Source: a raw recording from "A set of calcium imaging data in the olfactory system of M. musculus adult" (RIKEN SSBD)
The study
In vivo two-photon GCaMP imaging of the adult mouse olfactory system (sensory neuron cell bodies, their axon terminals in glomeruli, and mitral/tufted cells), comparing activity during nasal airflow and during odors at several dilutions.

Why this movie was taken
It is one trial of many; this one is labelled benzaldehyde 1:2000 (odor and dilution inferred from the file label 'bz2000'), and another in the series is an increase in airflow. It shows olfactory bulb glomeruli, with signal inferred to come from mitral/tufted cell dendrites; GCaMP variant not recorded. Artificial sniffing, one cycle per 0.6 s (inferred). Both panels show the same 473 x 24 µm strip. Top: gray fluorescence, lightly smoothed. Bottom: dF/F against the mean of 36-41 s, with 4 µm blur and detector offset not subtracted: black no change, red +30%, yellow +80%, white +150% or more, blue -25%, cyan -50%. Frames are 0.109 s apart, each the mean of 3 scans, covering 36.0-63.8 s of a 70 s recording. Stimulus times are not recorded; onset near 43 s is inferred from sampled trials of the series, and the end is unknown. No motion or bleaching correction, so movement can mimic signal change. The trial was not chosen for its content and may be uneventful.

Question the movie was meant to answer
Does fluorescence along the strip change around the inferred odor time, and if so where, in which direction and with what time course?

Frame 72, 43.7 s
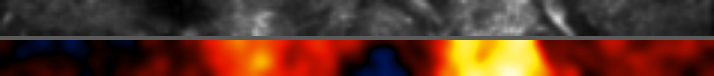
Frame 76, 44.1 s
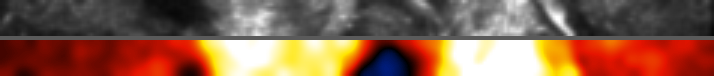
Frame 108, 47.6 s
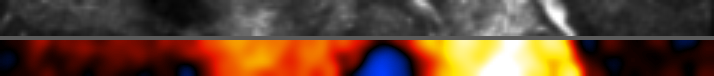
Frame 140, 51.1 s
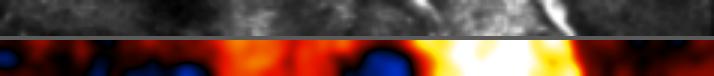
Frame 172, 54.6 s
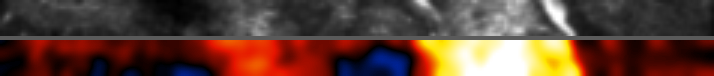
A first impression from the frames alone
An airflow-driven glomerular tuft loses both its calcium level and its sniff pulse during the odor, then regains both within about one sniff. At rest the tuft swings about 10% either side of reference with each sniff. From about 43.9 s it sinks below reference and its pulse nearly vanishes for about 12 s. Level and pulse then return together at 55.6-55.8 s. Losing the rhythm as well as the level is not what subtractive inhibition on an intact input would simply give. It suggests benzaldehyde removes the airflow-evoked input itself, through antagonism at the receptor, presynaptic inhibition of the axons, or strong shunting. The suppression eases while the neighbouring block is still strong, so it does not simply follow that block. In the airflow trial the same tuft is raised, which argues for an odor effect. Light bleeding in from bright neighbours would raise the tuft, so true suppression may be underestimated.

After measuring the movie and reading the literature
An odor silences a glomerulus's airflow rhythm
In one trial in one mouse, a spot in the olfactory bulb that pulses with every artificial sniff dimmed and lost about three quarters of its pulse during some 12 seconds of benzaldehyde, and when the odor apparently ended its brightness returned at once but its pulse only to about 70% of the earlier size.

Three things come first because they limit the claim. The pulse did not fully return: only 2 of 12 cycles after the odor reach the smallest resting cycle. There is one odor trial and no repeat. And no input signal was imaged, so the cause is untested.

What is seen is nevertheless clear. One glomerular tuft is the strongest sniff follower in view, swinging 14% either side of its mean at 1.67 Hz; more airflow raises it 21% and enlarges its pulse. Calling it airflow-driven is a reasonable inference, though ambient odor is not excluded. Around 43.6 s, when its neighbour lights up, its next pulse is already curtailed. Then 18 of 18 odor cycles are smaller than all 12 resting cycles, against 0 of 18 in the airflow trial. The pulse loses 73%, and the level averages 20-21% below rest. Near 55.6-55.8 s, as the excited regions start to fall, the level jumps back within about one sniff.

The loss is local, not strip-wide: 11 of 12 sniff-following tiles on the tuft lose over half their pulse, compared with 2 of 19 elsewhere. One of those two, at the left edge, also dims, so the tuft may not be the only such structure. Continuing rhythm elsewhere excludes halted sniffing. Averaging, reference choice, movement and clipping do not produce the effect, though scattered light probably contributes to the residual pulse and masks suppression at the margins.

The first reader argued that losing rhythm and level together means the input was removed. It does not: inhibition holding cells below spike threshold would erase both. Nor do the sizes settle it. Impulse-like drive predicts about the observed fall, sinusoidal drive a larger one. The slow decline over seconds and creeping return fit neither a pure on/off input nor any rival especially well.

One measurement favours an odor-bound cause over the obvious neighbour: at 58-60 s the strong block is nearly as bright as during the odor, yet the tuft stays released. Inhibition from unseen glomeruli remains possible. The nearest paper opened, PMC8059884, found suppressed mitral/tufted calcium nearly always accompanied by suppressed glutamate; PMC11908152 found suppression scaling with excitation in the field. I put reduced input at about one half and bulbar inhibition at about 40%.

What is left as new is a single worked example of an odor largely silencing an airflow rhythm in one glomerulus. The probable source paper, whose Figure 4 this file is labelled with, could not be read and may already show it.

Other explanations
1. Inhibition within the bulb acting on the mitral/tufted tuft (lateral, feed-forward, shunting or threshold effect), about 40%. For: neighbours are strongly excited at the same moment; suppression scales with excitation in the same field in PMC11908152; in anesthetized mice PMC8059884 found suppression more often in calcium than in glutamate, 1.8% against 0.7% of pairs. Against: release while the nearest block is strongly active, not decisive because the left territory and bright cell had fallen and glomeruli outside the 24 µm strip are unseen.
2. Loss of external tufted cell drive: cannot be separated from 1 or from reduced input; not given its own share.
3. Cross-adaptation of sensory neurons without prior excitation, about 5%. For: the incomplete pulse recovery. Against: no excitatory phase in the tuft.
4. Motion, focus, bleaching, saturation, scatter or processing, under 3%. Against: shifts up to 3 px change the ROI by at most 1.6%, no saturation; abrupt return of level; bleed-in of similar phase would add to the pulse.
5. Sniffing stopped during the odor, under 2%. Against: the left territory, spot at x340 and strong block oscillate at about 1.67 Hz throughout; 17 of 19 followers outside the tuft keep at least half their pulse.

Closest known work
NEAREST: PMC8059884 (opened in part), glutamate and calcium imaging of mitral/tufted cells. Same: odor-evoked decreases below baseline in glomeruli; respiratory coupling that depends on odor. Differs: in the passages read, no airflow-driven clean-air rhythm followed into its loss during an odor. What is left as new here is only that one example, with an airflow control, and without an input measurement.
PMC11908152 (opened in part): suppressed mitral/tufted glomeruli, benzaldehyde among the odors; suppression correlates with excitation in the field. No pulse analysis in passages read.
PMC3027679 (opened in part): rats with imposed nasal airflow; single units classed at rest and with odor, including non-synchronized and silent patterns.
PMC6597857 (opened in part): artificial inhalation; odor-evoked inhalation-linked suppression rare, its detection depending on baseline activity.
PMC7335155 (opened in part): odor antagonism in sensory neurons, inhibitory responses easier to detect in glomeruli; mixtures, not airflow. It cites Inagaki et al. 2020 on inhibition in sensory neurons (not opened).
PMC7378796 (opened in part): sniff-locking at rest in sensory terminals and projection neurons.
PMC13116878 (opened in part): basal glomerular activity partly airflow-driven.
PMC3610170 (opened): the search words found only a variability figure; nothing used.

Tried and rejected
Motion: simulated shifts change the ROI by at most 1.6%; registration gave 1.1-1.3 px apparent sideways shift around the tuft and 0.05-0.5 px elsewhere, attributed to changed brightness pattern.
Processing: the three-scan average keeps 95% of a 1.67 Hz pulse and is the same in every window, so it cannot create the loss. Reference choice: drop 18-26% with five windows. The excerpt (36.0-63.8 of 70 s) hides the first 36 s and last 6 s, so slow spontaneous changes before, and later pulse recovery, are unseen. It is a single optical plane in a narrow strip; a small focus change cannot be measured, but would not abolish a rhythm in one tuft and spare others. Detector offset is not subtracted, so true fractional changes may be larger.
Bleed-in: the odor-time pulse falls from 0.037 at x458 to 0.005 at x422, then rises again towards x404 (0.012), so bleed may explain part, not clearly all, of the residual. Halo subtraction deepens the dip, but the halo ROI carries its own pulse, so depths are only indicative.
Post-odor phases were not interpreted: fitted sniff frequency differs between windows (1.667 and 1.684 Hz).

